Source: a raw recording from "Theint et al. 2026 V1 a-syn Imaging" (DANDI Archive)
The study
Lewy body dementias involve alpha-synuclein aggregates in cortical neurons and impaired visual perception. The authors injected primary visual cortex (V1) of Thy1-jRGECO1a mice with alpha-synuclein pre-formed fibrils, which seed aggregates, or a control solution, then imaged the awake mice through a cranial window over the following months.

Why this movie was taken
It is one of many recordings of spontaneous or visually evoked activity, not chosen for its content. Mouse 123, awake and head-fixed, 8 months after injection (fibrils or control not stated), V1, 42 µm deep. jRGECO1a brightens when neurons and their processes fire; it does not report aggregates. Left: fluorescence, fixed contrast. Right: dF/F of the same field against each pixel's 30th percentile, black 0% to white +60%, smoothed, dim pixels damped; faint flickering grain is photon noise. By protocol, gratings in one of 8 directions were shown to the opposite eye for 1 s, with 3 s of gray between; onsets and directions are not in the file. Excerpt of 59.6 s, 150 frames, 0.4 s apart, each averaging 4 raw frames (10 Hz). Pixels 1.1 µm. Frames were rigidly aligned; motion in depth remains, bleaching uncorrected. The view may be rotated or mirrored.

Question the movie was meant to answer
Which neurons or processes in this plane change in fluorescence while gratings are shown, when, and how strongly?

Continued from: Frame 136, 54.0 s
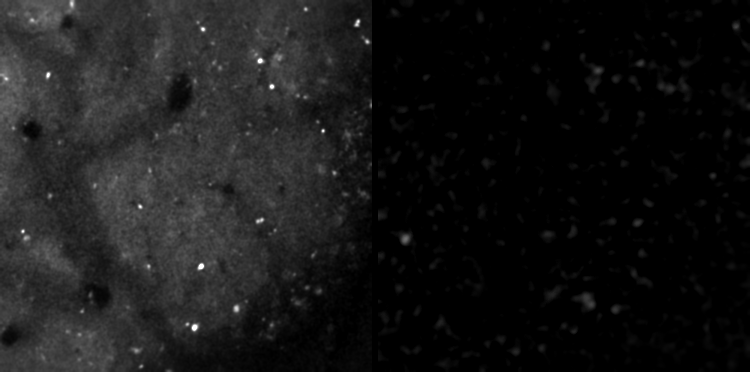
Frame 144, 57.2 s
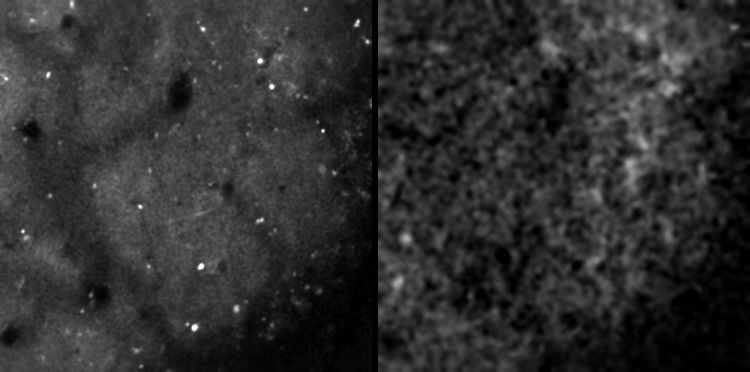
Layer 1 stays quiet, then goes through a weak shared rise and a stronger one. The neuropil is near or below baseline through 54.4 s, lifts by only about 5% at 55.2 s and is quiet again by 55.6 s. By 56.8 s tufts and axons are raised across most of the field, reaching very roughly 10 to 15% at 57.2 s. The weak rise lies near the expected 4 s grating cycle and the stronger one between cycles, so arousal or spontaneous firing probably contributes.

At 57.2 s a chain of brighter patches emerges from the large vessel-like gap's far side toward the tissue near the central gap. It may be several dendrites or axons recruited more strongly than the rest, or processes entering the plane. Movement is likely: a compact body raised from 54.8 to 56.0 s becomes a dark spot within the haze. The straight neurite is faintly visible, but the presumed dendrite's body reaches only about 30%. The small spot among the edge puncta fades by 54.4 s and returns at 57.2 s with the haze, most simply renewed firing, though re-entry into the plane is possible.

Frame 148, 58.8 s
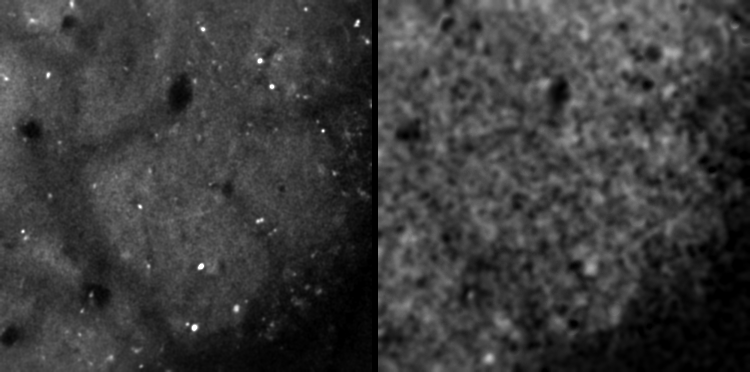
Layer 1 passes from one shared rise through a brief near-silence into another that is more uniform. The 57.2 s haze collapses by 57.6 s and is at or below baseline at 58.0 s. It returns evenly at 58.4 s and reaches very roughly 20% at 58.8 s. This build-up over two steps suits calcium rising as many tuft dendrites and axons fire together. It falls on the 4 s cycle extended from 6.8 s, favouring a grating response, though the 57.2 s event does not.

A few weak remnants of the chain of patches outlast the collapse, so local activity in some of it remains possible. The punctum near the lower margin stays weakly raised at 57.6 and 58.0 s, while puncta near the opposite edge remain dark within the haze at 58.8 s. The bright puncta again barely change as the haze collapses and returns, so the haze reflects the neurites rather than the light reaching the tissue. A small bright patch beside the large gap and a thin straight process near the fibre-rich margin at 58.8 s still permit a depth shift.

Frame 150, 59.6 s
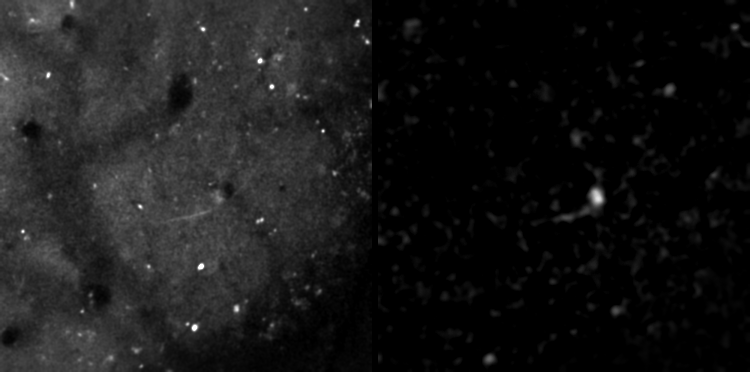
The presumed dendrite becomes strongly active as the population rise ends. Haze from tufts and axons falls by about a third by 59.2 s, when the body beside the central gap exceeds 60% with an arm on either side, and is at or below baseline at 59.6 s. The body stays at about 50% while one arm is nearly lost and the other shortens. A calcium transient that outlasts the population signal fits this, and the repeated pairing of body and arms supports one branching dendrite, or a small soma with its dendrites.

Movement may still contribute. The thin process near the fibre-rich margin vanishes just as the dendrite appears, reversing the exchange after 52.4 s, so the transient I allowed in a similar neurite at 54.0 s is less likely. The haze's last drop does not need movement: it is no faster than calcium signals reported by this indicator in other Thy1 mice (PMC6181368), and suits the population falling silent together.

The punctum near the lower margin and a small body near the opposite edge remain raised, perhaps local activity. Without stimulus onsets, none of these signals can be firmly tied to a grating.

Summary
Layer 1 of V1 holds mainly pyramidal tuft dendrites and axons. Firing admits calcium, which brightens jRGECO1a; their unresolved signals sum into a neuropil haze. Here the haze rose repeatedly across most of the field, typically by very roughly 10 to 20%, with quiet periods between (12.0, 20.0 and 59.6 s). Many peaks lie near a 4 s cycle (2.4, 6.8, 11.2, 14.8, 18.0, 22.8, 26.8, 31 to 32, 35.2, 42.4, 47.2, 50.8, 58.8 s), but others do not (1, 8.4, 16.0, 29.6, 40.0, 52.4, 57.2 s). The strongest rhythm was near 4.1 s, but irregular activity would match it about one time in twenty. Two other grating recordings from this dataset show a clearer 4 s rhythm, and a black-screen recording of this mouse shows none. This suggests, without showing, grating responses mixed with spontaneous or arousal-linked firing. The abrupt collapses fit population firing that stopped, because in V1 somata of anaesthetised Thy1-jRGECO1a mice the signal halves in 0.11 to 0.18 s (PMC6181368); bright puncta barely changed during them.

One presumed branching dendrite beside the central gap was strongly active at 39.2 to 40.8, 46.8 to 47.6, 51.2 to 52.8 and 59.2 to 59.6 s, and raised at 0.0 and 6.8 s. A separate compact body near it fired at 21.6 to 22.0 s and more weakly at 26.0 s. Other bodies brightened repeatedly.

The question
Partly. The movie shows what changes, when and roughly how strongly, but cannot tie changes to gratings because onsets and directions are absent. Neuropil changed most widely: quiet at 12.0 s, then very roughly 15 to 20% at 35.2 and 50.8 s and slightly more at 40.0 s. Among resolved structures the presumed dendrite changed most strongly and most often: its body was absent at 12.0 s, about 40% at 50.8 s, and about double its resting level at 40.0 and 52.4 s. The separate body nearly doubled at 21.6 s. These bodies are about 10 µm across, so they may be small somata or thick dendrites, and none was identified with confidence. Movement and unsynchronised timing prevent any claim of direction preference, and effects of fibrils cannot be judged.

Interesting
1. The presumed dendrite was active while the neuropil was quiet (0.0, 46.8, 51.6 to 52.0, 59.6 s) and twice led its rise (39.2 and 46.8 s). This could be a local dendritic spike or a whole-cell burst in one sparsely active neuron. Moderately sure it is calcium, since its body and arms recur together and a body this wide changes little with small depth shifts. Test: fast volumetric imaging of soma and tuft with a calcium-insensitive label.

2. A one-sided rim at the large vessel-like gap accompanied several haze rises (6.8, 35.2, 40.0, 50.8 s). Running or arousal may move tissue and activate it together; a change in vessel diameter could also make the rim. Low to moderate confidence. Test: label plasma and record running, pupil and stimulus times.

3. Most of the brightest puncta barely followed the haze. They may be indicator held in lysosomes, which is known in Thy1-jRGECO1a mice (PMC6181368) and was confirmed with a lysosomal marker after viral expression (PMC4846379), or autofluorescent deposits; resting boutons are less likely. Moderately sure they are not reporting activity. Test: emission spectra, lysosomal staining and unlabelled littermates.

